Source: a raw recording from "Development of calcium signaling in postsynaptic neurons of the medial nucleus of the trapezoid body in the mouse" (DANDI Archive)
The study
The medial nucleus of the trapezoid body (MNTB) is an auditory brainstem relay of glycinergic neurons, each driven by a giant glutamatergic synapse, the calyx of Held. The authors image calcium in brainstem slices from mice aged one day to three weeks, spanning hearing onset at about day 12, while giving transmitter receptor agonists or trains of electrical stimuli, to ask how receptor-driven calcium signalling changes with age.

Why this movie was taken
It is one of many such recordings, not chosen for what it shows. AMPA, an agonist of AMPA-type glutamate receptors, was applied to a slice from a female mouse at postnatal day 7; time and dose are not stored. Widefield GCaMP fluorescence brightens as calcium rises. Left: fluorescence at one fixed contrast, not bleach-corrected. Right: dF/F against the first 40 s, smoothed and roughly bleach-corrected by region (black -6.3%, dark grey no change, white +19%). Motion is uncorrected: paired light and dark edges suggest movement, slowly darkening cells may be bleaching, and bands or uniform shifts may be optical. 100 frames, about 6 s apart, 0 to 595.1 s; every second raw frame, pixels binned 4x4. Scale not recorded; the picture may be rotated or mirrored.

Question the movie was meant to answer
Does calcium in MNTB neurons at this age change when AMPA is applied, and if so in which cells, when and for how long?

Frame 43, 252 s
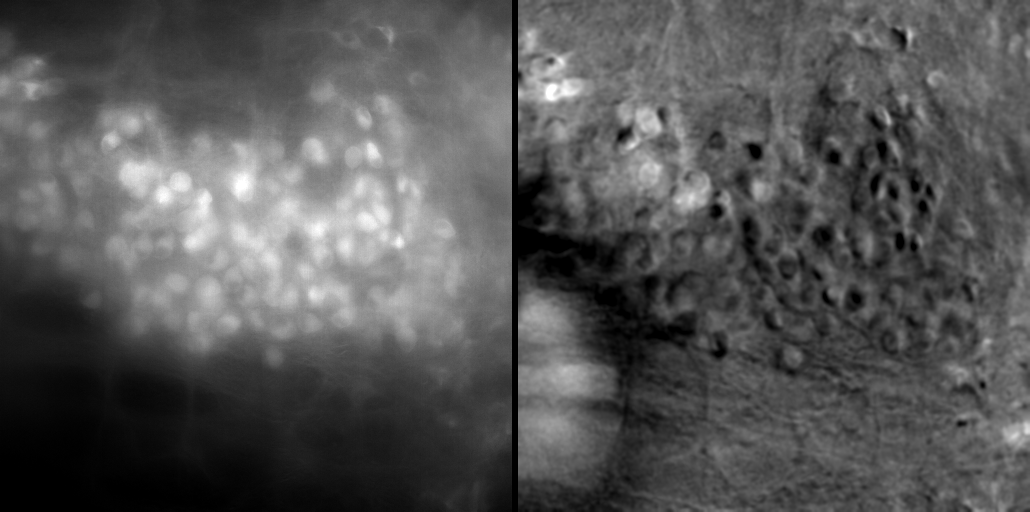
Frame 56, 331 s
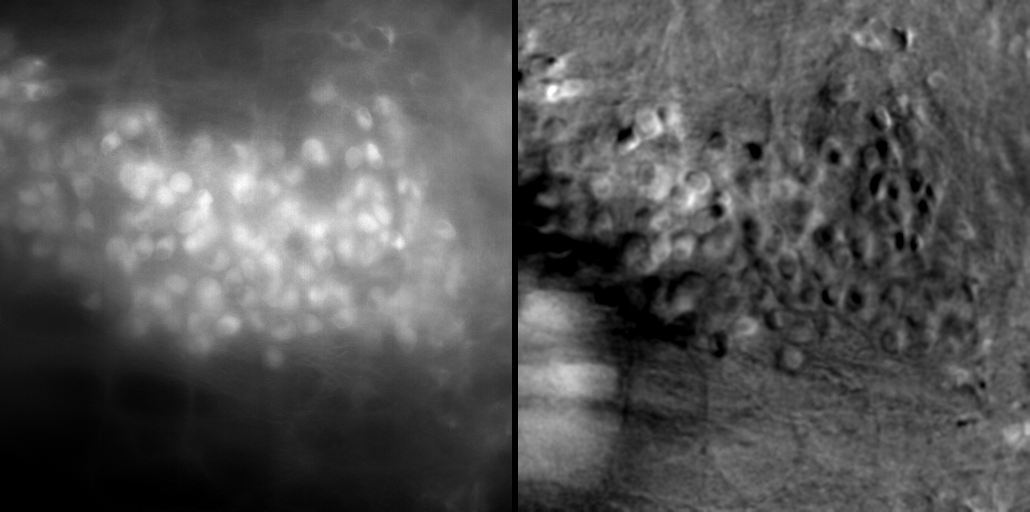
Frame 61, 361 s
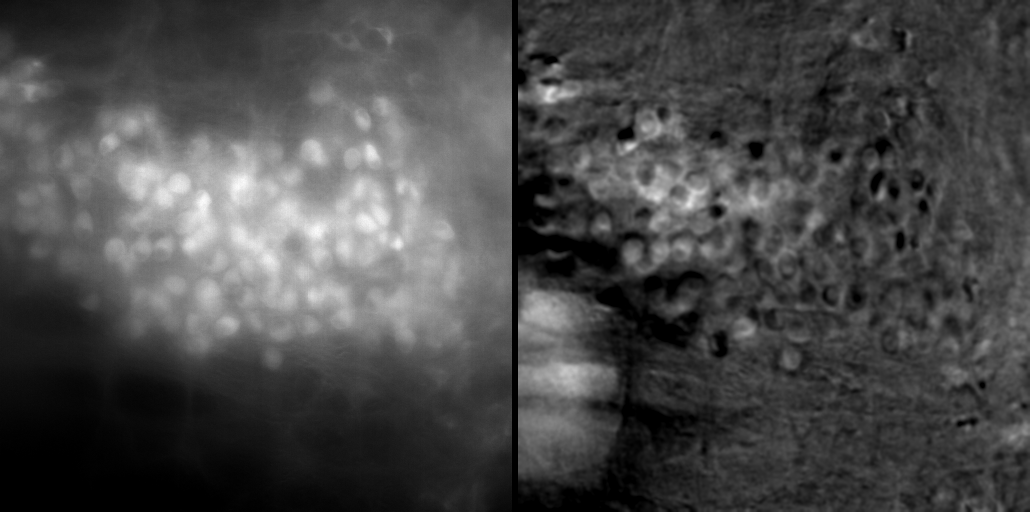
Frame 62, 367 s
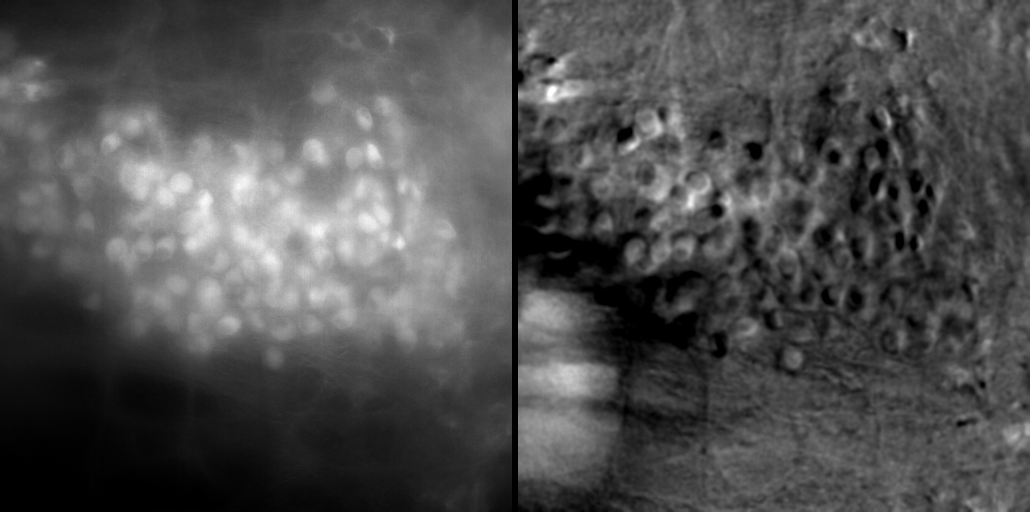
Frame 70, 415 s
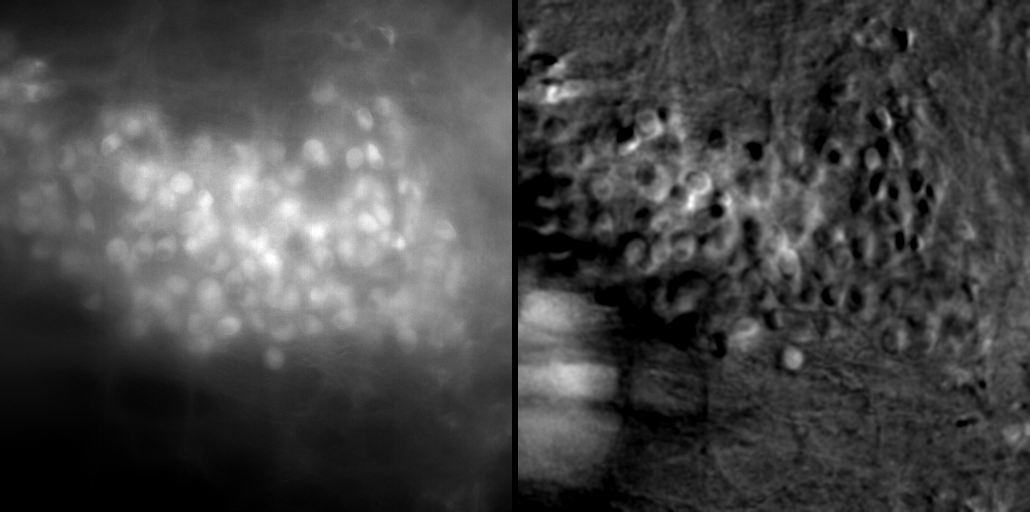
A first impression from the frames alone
MNTB neurons take turns: transients of about a minute are staggered over some 400 s instead of a shared response. Seen: somata brighten one by one from about 186 s to the last frame, and most lose half their rise within about a minute while others nearby are rising. Established: AMPA receptors desensitize quickly to AMPA, so a lasting agonist should leave only a small steady current. Inference: neurons may drift near a threshold and fire one regenerative, self-ending calcium event each, set by voltage-gated channels, store release or depolarization block, so that the drug sets the probability and not the amplitude of a response. That would differ from the graded joint rise expected from bath agonist. The notes report that NMDA in the same mouse lifted most of the nucleus together, so imaging alone does not make the response sparse.

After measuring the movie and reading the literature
AMPA makes brainstem neurons flash one by one
In one brain slice from a week-old mouse given the glutamate-like drug AMPA, 60 of 106 measured spots in a hearing-relay nucleus (51 by two separate methods) showed an abrupt, usually single calcium flash that mostly faded by half within a minute, at times spread over almost seven minutes; this was not clearly repeated in the four other usable movies, and its cause was not tested.

Neurons of the MNTB relay sound timing, and at postnatal day 7 they are still immature. The source study added AMPA to the bath and averaged 8-12 chosen cells per slice, describing the response as robust and sustained. The claim tested here is that in this slice the neurons instead brighten one at a time.

Two things come first against a wide reading: it is one slice, with no clear repeat in four other usable movies, and no vehicle or blocker recording exists to test the cause.

Within the slice the observation holds. After correcting drift, 60 of 106 nuclear sites brightened abruptly, 51 of them also when surroundings were not subtracted. None did in the first 150 s; onsets ran from 180 to 577 s. Each rose about 7% and fell to half in about 36 s. Size and rise time did not depend on when the cell fired, though sizes vary and later events decay somewhat more slowly. Of 41 sites followed for two minutes or more, one fired again. The nuclear mean barely moves, so averaging hides rather than creates the events.

Could processing have made them? Not most. Downward steps are nearly all the cells' own recoveries (20 of 24). But control points between somata gave 21 steps against 61 on somata, and 12 onsets fall beside motion jumps where 7 are expected. Cross-talk and motion may therefore account for part of the smaller events. Every second raw frame was dropped, which cannot create a spread of minutes.

The turns are not random. One end fires at about 265 s, the middle near 400 s, the next part near 505 s, and the far end almost never (1 of 22). Position explains a third of the timing; close neighbours still differ by about 70 s, less than chance even after removing the gradient.

In the NMDA movie from the same mouse, 121 of 141 sites rose, 80% of events between 168 and 213 s. P14 AMPA was mostly early, P21 optical, one young slice undecided, another unusable.

A threshold event is the preferred explanation, untested. The authors left voltage-gated channels unblocked and saw AMPA-evoked spikes in 1 of 4 P7 cells, against 4 of 5 with NMDA. The spatial order leaves slow or uneven drug arrival as a serious rival; slow injury is less likely because calcium recovers.

The passages read in the paper do not mention staggered onsets; Fig. 2A could not be seen. The closest paper opened describes non-simultaneous agonist responses in two hippocampal cell classes (PMC12839610). What is left as new is the minutes-long, ordered series of mostly single events in MNTB.

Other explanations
1. Slow or uneven AMPA arrival triggering ordinary transients in order (about 28%). For: onset gradient, far end almost silent, neighbours alike. Against: field-wide brightening near 170-190 s in both movies hints at one solution arrival (inferred); NMDA in the same mouse was joint without an x-gradient; close pairs (<30 px) still differ by a median 69 s.
2. Delayed excitotoxic calcium failure or slow injury in a stressed slice (about 10%). For: slow spread, late onset, tissue deformation. Against: calcium falls back to half in 40/40 testable events and outlines mostly persist.
3. Network or paracrine relay (about 6%). For: neighbours closer in time than shuffles, also after removing the plane. Against: gaps of about 70 s are slow; MNTB has little recurrent excitation (established knowledge).
4. Spontaneous transients unrelated to AMPA (about 4%). For: no vehicle movie. Against: no event at the main threshold in the first 150 s.
5. Motion, focus or optical cross-talk as the main cause (about 2%). For: 12 of 61 onsets near motion jumps, 21 off-soma steps. Against: 49 not near jumps, the same spread without ring subtraction, whole somata brighten in raw crops.

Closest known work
Nearest opened: PMC12839610 (passages): hippocampal cultures and adult slices; neurons respond non-simultaneously to glutamate agonists, KCl and others, with about 80 s delay in one population for domoate. Same: bath agonist, cell-to-cell onset differences. Differs: two cell classes, explained by early GABA release. Left as new: mostly single, similar-sized events spread over about 400 s and ordered in space within MNTB, a glycinergic nucleus. That neurons answer a bath agonist at different times is not new.
PMC13679670 (opened): same data set and drug; reports averaged, sustained AMPA responses, not staggered onsets.
PMC9313431 (not opened, abstract): abrupt delayed calcium deregulation in cortical neurons under glutamate. Differs: linked to mitochondrial failure; here calcium recovers.
PMC11232372 (passages): calcium-loaded injured neurons in neonatal slices do not respond to NMDA puffs; healthy ones show a propagating transient to a brief puff. Differs: no minutes-long one-by-one recruitment.
PMC9795003 (abstract only): asynchronous delayed calcium rise under depolarization in cultured hippocampal neurons; mainly about calcium within cells.

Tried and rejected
Right-panel dF/F was not used for measurement because uncorrected motion gives bright and dark edges. A display-gamma fit was inconclusive: exponent 1 was the most uniform across regions, 0.83 fits bright regions only. Sites outside the nucleus that step at 162-180 s were excluded, as they follow a field-wide optical change. The first event list contained double counts and was replaced by a version with a dead time. Steepest raw dF/F rise as an alternative onset also gives a wide main-movie spread (10-90%: 144-505 s, vs 180-192 s for NMDA) but includes shared optical changes. End-of-record contrast gave no sign that fired cells were lost (one side only). Added in a check: detection without the ring, off-soma points, downward-step audit, follow-up for repeats, neighbour timing after removing the plane, motion-jump overlap. Searches for MNTB waves, excitability and diffusion found no closer precedent.

